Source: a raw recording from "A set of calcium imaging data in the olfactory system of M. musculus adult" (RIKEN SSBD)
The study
In vivo two-photon GCaMP imaging of sensory neuron cell bodies, their axon terminals in glomeruli, and mitral/tufted cells, comparing activity during nasal airflow and during odors at several dilutions.

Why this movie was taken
It is one trial of a series, here with increased nasal airflow (rates unknown) rather than an odor; a companion trial used benzaldehyde. It shows olfactory bulb glomeruli in a living adult mouse; that the signal comes from mitral/tufted cell dendrites is inferred, and the GCaMP variant is not recorded. Artificial sniffing, about 0.6 s per cycle (inferred). Both panels show the same 445 x 24 µm strip (0.66 µm per pixel, enlarged 3x). Top: gray fluorescence, fixed contrast, lightly smoothed. Bottom: dF/F against the mean of 36-41 s, 4 µm blur: black no change, red +30%, yellow +80%, white +150% or more, blue -25%, cyan -50%. 262 frames, 0.107 s apart, each the mean of 3 scans, cover 36.0-63.9 s of a 70 s recording. Stimulus times are not recorded; onset near 43 s is only inferred from sampled trials of the series, and the end is unknown. No motion or bleaching correction, and detector offset was not subtracted, so tissue shifts or drift can mimic signal changes. The trial was not chosen for its content and may be uneventful.

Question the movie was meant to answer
Does glomerular calcium signal change when nasal airflow is increased, and if so where, when and in which direction?

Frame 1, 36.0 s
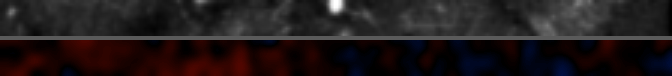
The mouse's olfactory bulb is idling under ordinary artificial sniffs, before the inferred airflow increase. In its glomeruli, axons of sensory neurons sharing one odorant receptor release glutamate onto mitral and tufted cell dendrites, while periglomerular and short-axon cells regulate that transfer. Calcium entering active dendrites brightens GCaMP, so the signal, here inferred to be postsynaptic, reports input already shaped by local inhibition. Other work shows that many sensory neurons also respond to air pressure through their odor-transduction cascade, so airflow alone can drive some glomeruli and, via interneurons, suppress others. Stronger flow tests which happens here.

The dendritic neuropil gives diffuse, moderate fluorescence, densest in a patch toward one end that is probably part of a glomerulus. The small, intensely bright body near mid-strip may be a strongly labelled cell or process; its brightness alone does not show activity. Calcium in the half away from the dense patch sits modestly above its own 36–41 s mean, whereas the other half is near or slightly below it. This uneven state could be a sniff-locked fluctuation, at roughly six frames per cycle, or spontaneous activity, though slight tissue movement could produce it too. No strong, glomerulus-wide activation is present.

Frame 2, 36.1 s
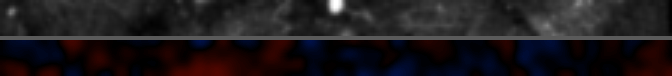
The glomeruli are still between ordinary sniffs or responding only weakly to one, with no strong calcium response under way. The modest elevation across the half away from the dense patch shrinks 0.1 s later: calcium in the far neuropil slips from about +4% to +1% of its own mean, while a weak rise persists in the neuropil closer to the bright body. The dense patch and its surroundings remain a mix of small ups and downs.

A loss this small in one frame cannot be assigned firmly, but it is shared along the far neuropil, and independent photon noise should largely average out over such an area. It may be the falling side of a small sniff-locked transient. Its speed does not exclude calcium: in the companion odor trial the same dendrites lose most of each sniff's rise within about 0.2 s. Slight tissue movement remains an alternative, and only a rise recurring about every 0.6 s would favor the sniff.

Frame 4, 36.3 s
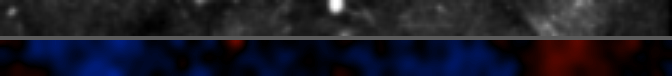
The dense patch, probably part of one glomerulus, now moves apart from its neighbours while the mouse is still breathing at baseline. Its signal climbs modestly above its own mean within about 0.1 s and holds for a second frame, narrowing to match the patch, roughly 45 µm wide. Most neuropil elsewhere slips slightly below its mean, including the region near the bright body that was raised before.

One possibility is that an ordinary sniff is driving this glomerulus's sensory axons, so its mitral and tufted dendrites take up calcium while neighbours sit in another phase of the cycle. Lateral inhibition could deepen their dip, but nothing here demonstrates it. A small focus shift from pulse or breathing could also brighten one patch and dim the rest. Such broad, coherent changes make photon noise alone a poor explanation. Recurrence about every 0.6 s would support sniff-locking, though breathing-linked movement could share that rhythm.

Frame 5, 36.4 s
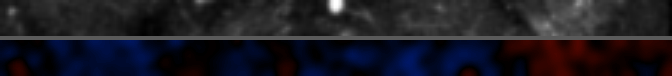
The neuropil in and around the dense patch stays modestly above its baseline mean for a third frame, roughly 0.2 s after its rise began, still under ordinary sniffs. Such persistence suits GCaMP, which holds calcium for a few hundred milliseconds after dendrites are excited, and makes independent photon noise a poor explanation. A small sniff-driven input to this glomerulus is therefore plausible, though a breathing-linked focus shift could last as long.

The elevated zone no longer matches the patch: it now extends, weakly and unevenly, over about 110 µm to the nearby end of the strip, so the previous note's tight fit to one glomerulus was fleeting. Neighbouring dendrites may have joined late, or flicker may be blurring the edge. Elsewhere, most neuropil remains slightly below its mean, with the dip breaking up at the far end. That loosening is within baseline flicker and gives no sign of inhibition being released.

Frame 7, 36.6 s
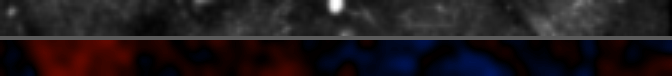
The neuropil far from the dense patch has swung from slightly below its baseline mean to modestly above it within about 0.1 s, still under ordinary sniffs. By the next frame the rise is strongest across about 70 µm, perhaps the dendrites of one glomerulus, and continues weakly toward the bright body. Much the same half was raised at 36.0 s, so it has returned after roughly one 0.6 s sniff cycle.

That recurrence favours sniff-locked input over random flicker. Meanwhile the dense patch has slipped back near its mean, so the two regions peak at different times. Sensory axons with different receptors can fire at different sniff phases, which would probably produce such alternation. One repeat is not yet a rhythm, though, and tissue rocking with breathing could brighten opposite ends in turn.

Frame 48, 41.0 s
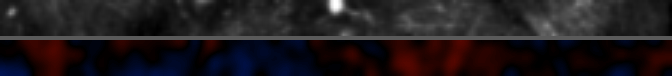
The glomeruli are still at baseline, with no lasting gain or loss of calcium before the inferred airflow onset, but their sniff rhythm is now established. Calcium in the neuropil far from the dense patch has risen and fallen on every 0.6 s cycle since 36.6 s, usually by about 5% either side of its mean. The latest swing dips at 40.5–40.6 s, reaches +12% at 40.8 s, the largest so far, and is fading by 41.0 s.

Air pressure or ambient odor probably drives sensory axons on each cycle. The neuropil between the bright body and the dense patch, low during the 36.6 s rise, now swings with the far region. The dense patch runs about half a cycle out of step, with the timing switching abruptly at its edge. In other anesthetized mice, tufted and mitral cells prefer different sniff phases (PMC7378796), so opposed timing can be neural, although sniff-linked focus shifts could also brighten one tissue as they dim the next. An airflow response must outlast or exceed these swings.

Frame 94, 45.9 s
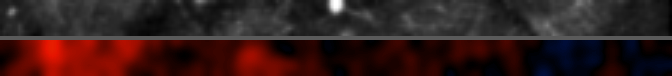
The glomerular dendrites switch abruptly from small sniff swings to a strong response, probably because increased airflow drives their sensory axons harder. Calcium in the far glomerulus, about 70 µm wide, leaves baseline at 44.2–44.3 s and averages about +41% by 44.4 s. It is highest on the second sniff, at 45.1 s (+44%, locally about +60%), then peaks at +39% at 45.6 s and fades to +19% by 45.9 s without reaching its mean.

A zone about 45 µm wide, between the far glomerulus and the bright body, climbs to +26% at 45.1 s. The territory between the bright body and the dense patch starts within about 0.1 s of the far glomerulus, but reaches only +10–15% per sniff and nearly empties between sniffs.

The dense patch instead steps down by about 4%, dipping most near the others' peaks, so its half-cycle alternation continues. A drop timed to the onset is unlikely to be gradual bleaching; lateral inhibition, reduced input or a focus shift could cause it. Sideways movement is far too small to explain the large rises.

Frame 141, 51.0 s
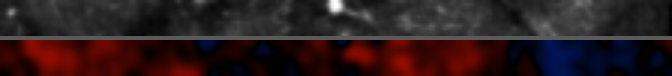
The territory between the bright body and the dense patch now strengthens while the far glomerulus weakens. Its dendrites, nearly empty in the gap between sniffs at 45.9 s, reach about +24% on the very next sniff at 46.3 s, +23% at 47.5 s and +25% at 50.5 s, locally up to about +40% over roughly 65 µm. Sniffs in between give only +10–16%, so input or local inhibition seems to vary from cycle to cycle rather than building steadily. After the 50.5 s peak this territory stays above its mean through the next gap. The process beside the bright body rises with it.

The far glomerulus remains sniff-paced, but its peaks shrink from +34% at 46.3 s to about +17% by 51.0 s, and its troughs return close to the mean. Receptor adaptation is a plausible cause; in mice given prolonged odor, glomerular habituation was mainly peripheral (PMC4585128). The zone between the far glomerulus and the bright body fades sooner, mostly by about 48 s.

The dense patch still dips when the others rise. Its quick recovery does not by itself favor movement, because large odor-driven swings in neighbouring glomeruli are as fast.

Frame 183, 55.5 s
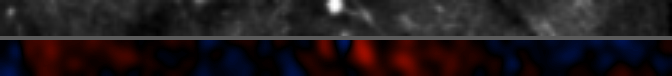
The glomeruli have lost most of their sustained calcium and are again driven sniff by sniff. The far glomerulus's peaks shrink gradually from about +17% to +10%, and its troughs reach its mean or slightly below from about 52.6 s. The territory between the bright body and the dense patch still gives larger single sniffs, +17% at 52.2 s and +15% at 54.0 s, before falling to baseline at 54.9–55.0 s. Both then rise together to only about +10% at 55.2–55.3 s and are fading by 55.5 s. This gradual decline probably reflects receptor adaptation or growing local inhibition rather than an abrupt end of stronger airflow, although stimulus times are missing. Their shared timing suggests a common sniff drive.

The dense patch remains slightly below its mean, with its half-cycle alternation intact. A persistent gain–loss pair flanking the bright body marks a sideways tissue shift of about half a micrometer, which could add to the rise in its neighbouring process. That process nevertheless follows the adjoining territory's sniffs, and it brightens strongly in the companion odor trial, so calcium entry probably contributes.

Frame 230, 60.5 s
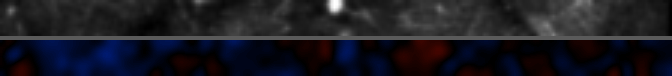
The glomeruli's airflow response ends within about one sniff, probably because stronger airflow stops. The far glomerulus still reaches +13% at 55.8–55.9 s and +9% at 56.4 s, then falls to −5% at 56.7 s; later sniffs lift it only near or just above its mean, and its troughs deepen to about −10%. The territory toward the dense patch gives its last clear response, +7%, at 55.9 s, then stays mostly below its mean until small rises begin at 60.1 s. In the companion odor trial the main responses collapse at almost the same time, near 56 s, which supports a shared stimulus end.

The far glomerulus continues to swing with each sniff on its lowered level. Adapted receptors or lingering inhibition could lower it; a lasting focus change is possible, but gradual bleaching fits poorly with a drop confined to this territory and timed to the end of the response.

The dense patch returns to its mean or slightly above and swings more widely, still opposite the far glomerulus. The process beside the bright body loses its rise although the sideways shift persists, so calcium probably contributed to that rise. A brief tissue jolt at 59.0–59.2 s makes the changes in those frames unreliable.

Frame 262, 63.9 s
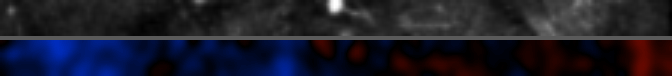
The two glomerular territories end the trial in different states. The one between the bright body and the dense patch recovers responses to some sniffs: it averages +14% at 60.7 s and again at 61.1 s, locally about +25%, then about +7% at 62.4 s and +10% at 63.6–63.7 s, with little response on other cycles. After the last peak it falls to near its mean over about 0.2 s. The far glomerulus still swings every 0.6 s, but from about −10% only up to just below its pre-airflow mean, and it finishes near −11%.

Sniff drive therefore has not weakened everywhere. Occasional strong responses in one territory might reflect varying input or release from local inhibition, while receptor adaptation or inhibition confined to the far glomerulus could hold its level down. Local focus drift is not excluded; bleaching is less likely, because the companion trial shows no such late loss there.

The dense patch again runs half a cycle opposite, rising as the far glomerulus dips. Fine processes brighten in place in the near territory, as active dendrites would, and the fall after each peak is no faster than in odor-driven sniffs. Sniff-linked focus shifts may still contribute.

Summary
Olfactory sensory axons excite mitral and tufted cell dendrites in each glomerulus, while local interneurons adjust that transfer. GCaMP reports calcium, inferred here to be in those dendrites. From 36 to 44 s, ordinary sniffs produced small swings every 0.6 s, shared by most of the strip but half a cycle opposed in the dense patch. At 44.2–44.4 s the far glomerulus jumped to about +41%, peaked at +44% on the next sniff (locally about +60%), then gave progressively smaller sniff-paced peaks. A zone between it and the bright body reached +26% but faded by about 48 s. The territory between the bright body and the dense patch started at nearly the same moment, at about +15%, and gave its strongest sniffs, about +25%, at 46.3, 47.5 and 50.5 s. Responses ended at about 56.5 s. The far glomerulus then swung mostly below its mean, while the near territory later responded to some sniffs. The dense patch dipped about 2–4% during the response and recovered.

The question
Yes for a change, only partly for its cause, because stimulus times are unrecorded. Calcium rose strongly and selectively in the far glomerulus, more briefly in the neighbouring zone, and moderately but for longer in the near territory. All began at about 44.3 s, far exceeded baseline swings and ended at about 56.5 s. The dense patch fell slightly, within what a focus shift could produce. The companion odor response began at about 44.0 s and its main part collapsed near 56 s, so both trials fit a stimulus of roughly 12 s reaching the nose later than the inferred 43 s. Stronger flow also carries more ambient odor, so mechanical drive is plausible but not isolated. In anesthetized rats, odorless nasal airflow can pace mitral and tufted cells (PMC3027679). One airflow trial cannot establish cause.

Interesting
1. Territories that start together decline differently: the far glomerulus fades steadily, its neighbouring zone faster, and the near territory keeps responding irregularly. Receptors may differ in pressure sensitivity or adaptation, or local inhibition may differ. Fairly sure of the difference; its cause is unknown. Compare repeats with timed airflow, imaging axon terminals and dendrites together.

2. The far glomerulus drops below baseline as the response ends and averages about −5% for the remaining 7 s, still swinging with each sniff. Adapted receptors or lasting inhibition could suppress its basal drive. The drop is confined to this territory and absent from the companion trial, so simple bleaching is unlikely, but focus drift remains possible. Test with no-stimulus trials, a calcium-insensitive reference fluorophore and GABA receptor blockers.

3. The dense patch swings half a cycle opposite its neighbours before, during and after the response, with an abrupt change of timing at its edge, and does so in the companion baseline too. Different sniff phases or lateral inhibition are plausible; the speed is no objection, since odor-driven swings are as fast. I have moderate confidence that it is neural, because sniff-linked focus shifts could also oppose neighbouring tissues. Record airflow with a reference fluorophore and vary the artificial sniff rate independently of breathing.

